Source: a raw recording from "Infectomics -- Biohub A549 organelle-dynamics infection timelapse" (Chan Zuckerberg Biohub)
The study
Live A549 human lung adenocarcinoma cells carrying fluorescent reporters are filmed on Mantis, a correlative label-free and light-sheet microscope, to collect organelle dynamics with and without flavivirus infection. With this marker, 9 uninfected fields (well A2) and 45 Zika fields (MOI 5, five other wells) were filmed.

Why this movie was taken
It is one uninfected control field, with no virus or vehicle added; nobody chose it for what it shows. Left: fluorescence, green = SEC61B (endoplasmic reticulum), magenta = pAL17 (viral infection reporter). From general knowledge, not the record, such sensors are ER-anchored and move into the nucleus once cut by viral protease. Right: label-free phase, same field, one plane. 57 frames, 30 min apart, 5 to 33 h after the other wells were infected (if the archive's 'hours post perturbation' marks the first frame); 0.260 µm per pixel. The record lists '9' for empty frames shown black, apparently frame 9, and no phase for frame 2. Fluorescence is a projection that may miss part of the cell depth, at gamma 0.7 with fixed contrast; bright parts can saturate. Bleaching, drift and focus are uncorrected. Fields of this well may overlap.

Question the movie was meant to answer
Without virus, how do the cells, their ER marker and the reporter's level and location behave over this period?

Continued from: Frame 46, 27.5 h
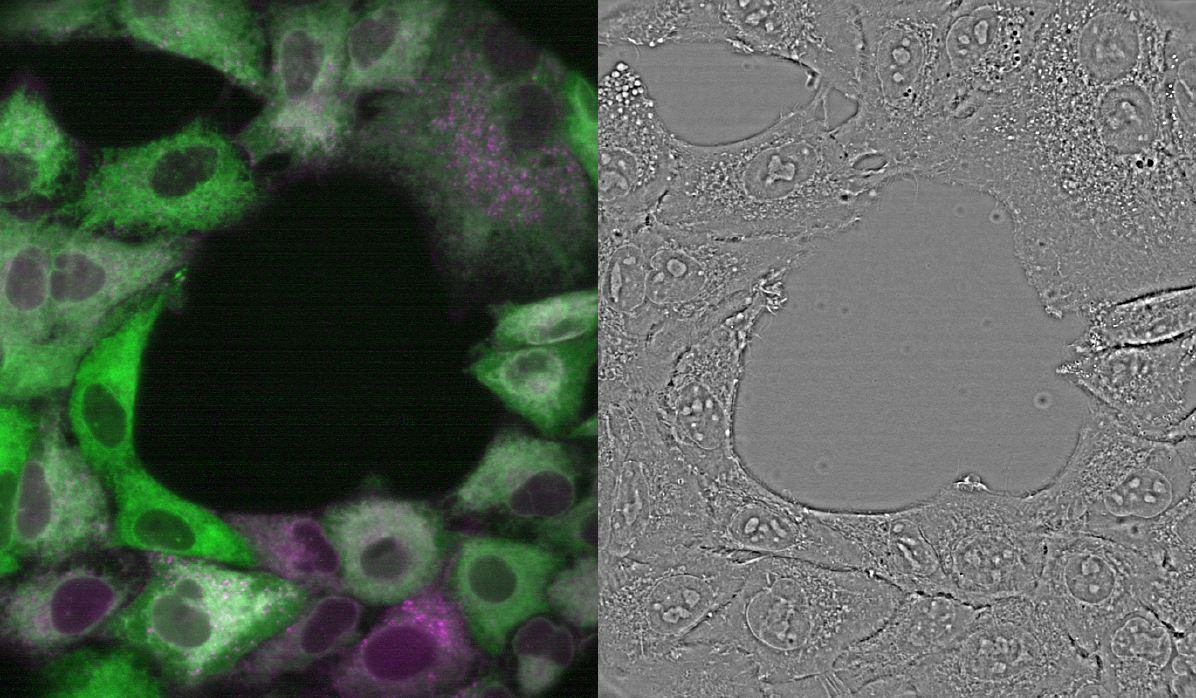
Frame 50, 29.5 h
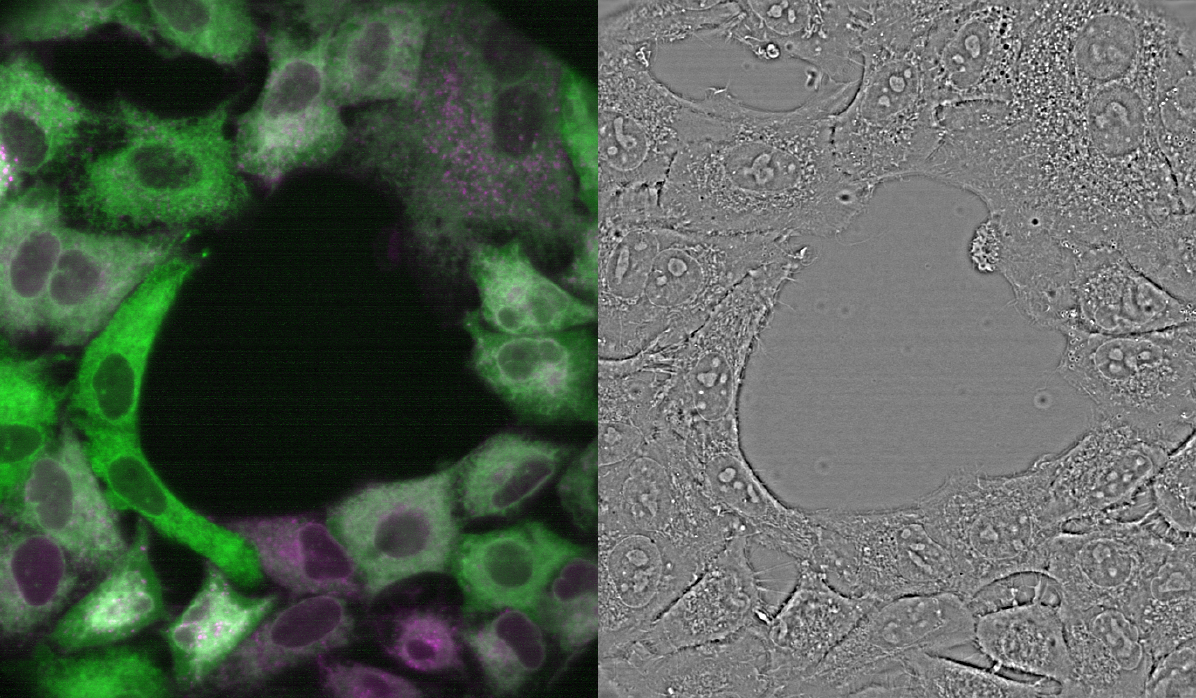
Two more cells below the gap divide, and pAL17 behaves alike in both. The puncta-rich, SEC61B-strong cell, which carried a small accessory nucleus or lobe, contracts and loses its nuclear outlines by 28.5 h. It is two blebbing spheres at 29 h and two angular, re-spreading cells at 29.5 h. Its puncta scatter through the cytoplasm and reach both daughters, as expected of vesicles partitioned at division.

The SEC61B-poor, puncta-bearing cell is flat at 28.5 h. At 29 h it is round, with a bar-shaped reporter-poor zone matching a phase band, probably a metaphase plate. By 29.5 h it has become a compact cell with a small nucleus, still darker in pAL17 than its crowded cytoplasm, with a probable sister at the field edge, so re-import is only beginning. Before division both mothers' nuclei held about 0.7 of the surrounding pAL17, and the puncta-rich one was at least as bright; the second only looks more nuclear because it has little SEC61B.

Rounding opens a space under the lower SEC61B-rich daughter, which stretches along the still-taut margin. Opposite, the angular daughters flatten. The broad cell keeps a granular ruffle containing faint pAL17 but little SEC61B, while nearby fronts advance only modestly.

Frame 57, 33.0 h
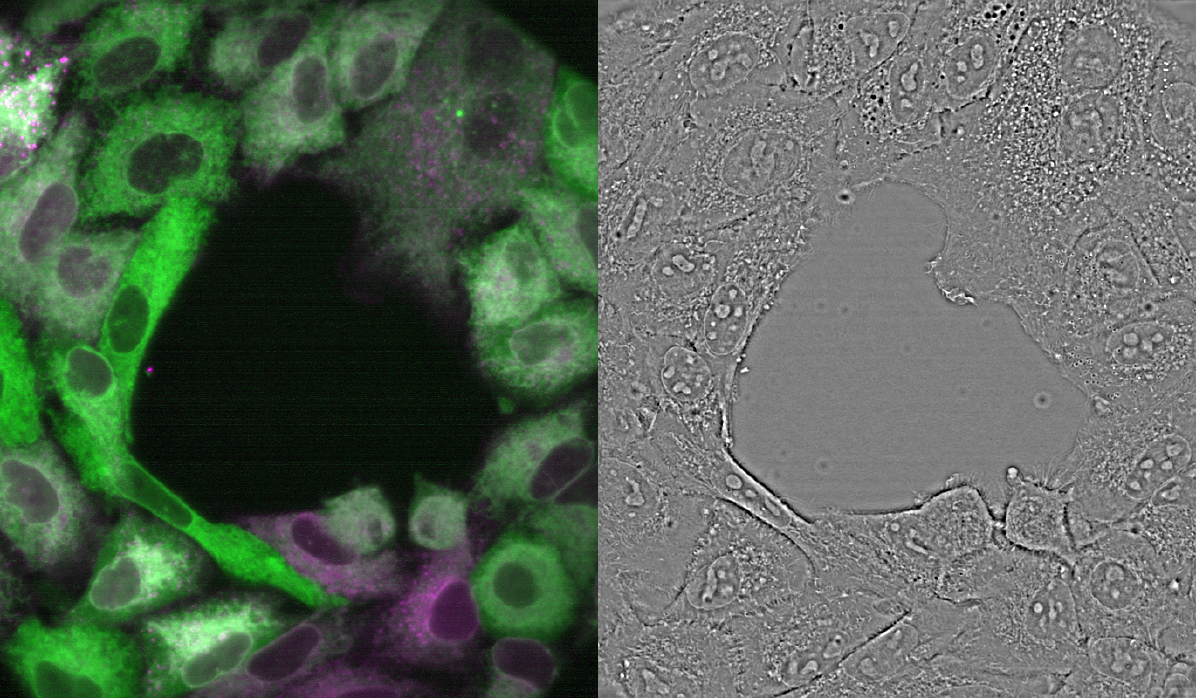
The system ends the movie by sealing its upper opening while the main gap stays open. Surrounding cells spread across the upper opening by about 32 h. At the main gap, the upper SEC61B-rich daughter turns its thin tip into a broad front, reaching the cell above by 32.5 to 33 h. Its sister is drawn into a narrow spindle with an elongated nucleus, probably by tension, as a paler cell moves in between. The broad cell's lamella advances beneath its shrinking ruffle.

Below the gap, a moderately SEC61B-positive cell is flat at 32 h, contracted around an ER-free centre at 32.5 h and two compact cells at 33 h. This is a daughter of the edge cell that divided at 13 h, so one cell cycle here took about 19.5 h. Its retraction enlarges the gap by only about 2% at 32.5 h, and the gap is smaller again at 33 h. Its nucleus had kept pAL17 near 0.6 of the cytoplasm since about 17 h, while the nucleus of the cell that rounded at 29 h re-spreads at nearly 0.8. A puncta-rich cell enters at the upper corner.

Thus, across this virus-free record, ER organisation recovers after division, and pAL17 stays a moderate nuclear presence in essentially all cells, with no sustained shift into nuclei.

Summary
These uninfected A549 cells crawl, touch and divide, covering an open substrate while keeping their ER organised. At 5 h they lie in scattered groups; by 11 h they form a chain, and by 17 h they are closing a ring around the open area. Cell-free substrate falls from about 69% of the field at 5 h to 15% at 33 h. Motility is mesenchymal-type: one cell breaks its tethers at about 20 h and crosses to the far border. Two edge types then coexist, taut concave margins, probably under actomyosin tension, and slowly advancing lamellae. The upper opening seals by about 32 h, but a main gap of about 4,300 µm² remains at 33 h; mitotic retraction enlarges it only briefly and slightly. At least fourteen divisions are seen or strongly implied between 11.5 and 33 h, and one cell followed from birth at 13 h divides again at 32.5 to 33 h, a cycle of about 19.5 h. Cells typically contract within one or two frames and re-spread over a few hours. SEC61B surrounds the chromosome region during mitosis, passes to both daughters and outlines their nuclei again. pAL17 is brightest in cytoplasm and puncta, with a moderate signal over nearly every nucleus.

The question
The movie answers much of it. Cells stay attached, motile and proliferative, with no obvious widespread death. The ER marker follows cell shape and division, with large differences between cells but no lasting reorganisation (5, 14.5, 27.5, 33 h). pAL17 is present over nuclei without virus throughout, typically at 0.6 to 0.9 of the surrounding cytoplasm, and the median does not rise (0.78 at 5 to 7.5 h, 0.60 at 31.5 to 33 h). Ratios reach only about 1.2, briefly after one division (21 h) or where neighbours confuse the measurement. A second field of the same well behaves alike. In one Zika field the same measurement gives ratios of 2 to 7 in many cells from about 11 h, so strong relocation is distinguishable from the baseline, although a magenta nucleus alone is not evidence of infection. pAL17 level falls: nuclear signal drops by about 45% in the edge-cell lineage between 11 and 17 h, then stays nearly flat to 32 h; the undivided upright cell also dims. Bleaching, synthesis and division cannot be separated. One Zika field does not give the frequency of infected cells in the wells.

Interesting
1. The apparent nuclear-positive subset is mostly a matter of SEC61B level. Cells with little ER marker look nuclear in the overlay (5, 20.5, 27.5 h), but SEC61B-strong cells such as the upright one hold as much nuclear pAL17 (5, 11 h), and the nuclear share is similar in both. Confidence is high for the pattern. The cause, unanchored reporter, leaky cleavage or out-of-focus cytoplasm, is open; pAL17 in ER-free ruffles (23.5, 29.5 h) supports an off-ER pool. In related work, nuclear reporter signal was normalised to ER signal to correct for such haze, and uninfected cells showed no increase (PMC9640912). An uncleavable sensor, volume imaging and blots for cut reporter would test it.

2. pAL17 leaves the chromosome region in mitosis and returns to every daughter nucleus that could be followed, whatever the mother's SEC61B (13 to 14.5, 20 to 21, 24.5 to 25.5, 29 to 30 h), usually restoring the earlier ratio. Re-import of a soluble pool fits. Confidence is moderate. Faster imaging of mitotic exit with a chromatin marker would test whether daughters briefly overshoot, as at 21 h.

3. Some newly formed nuclei are cleft or lobed, then become smooth ovals within hours (20.5 to 21, 23.5 to 27.5 h), but the migrant cell and an upright-cell daughter also show notches long after division (27.5, 33 h). Envelope expansion after mitosis, or changing tension during spreading, could explain this. Confidence is moderate for the change and low for the mechanism. Lamin and chromatin imaging in three dimensions, with and without myosin inhibition, would test it.

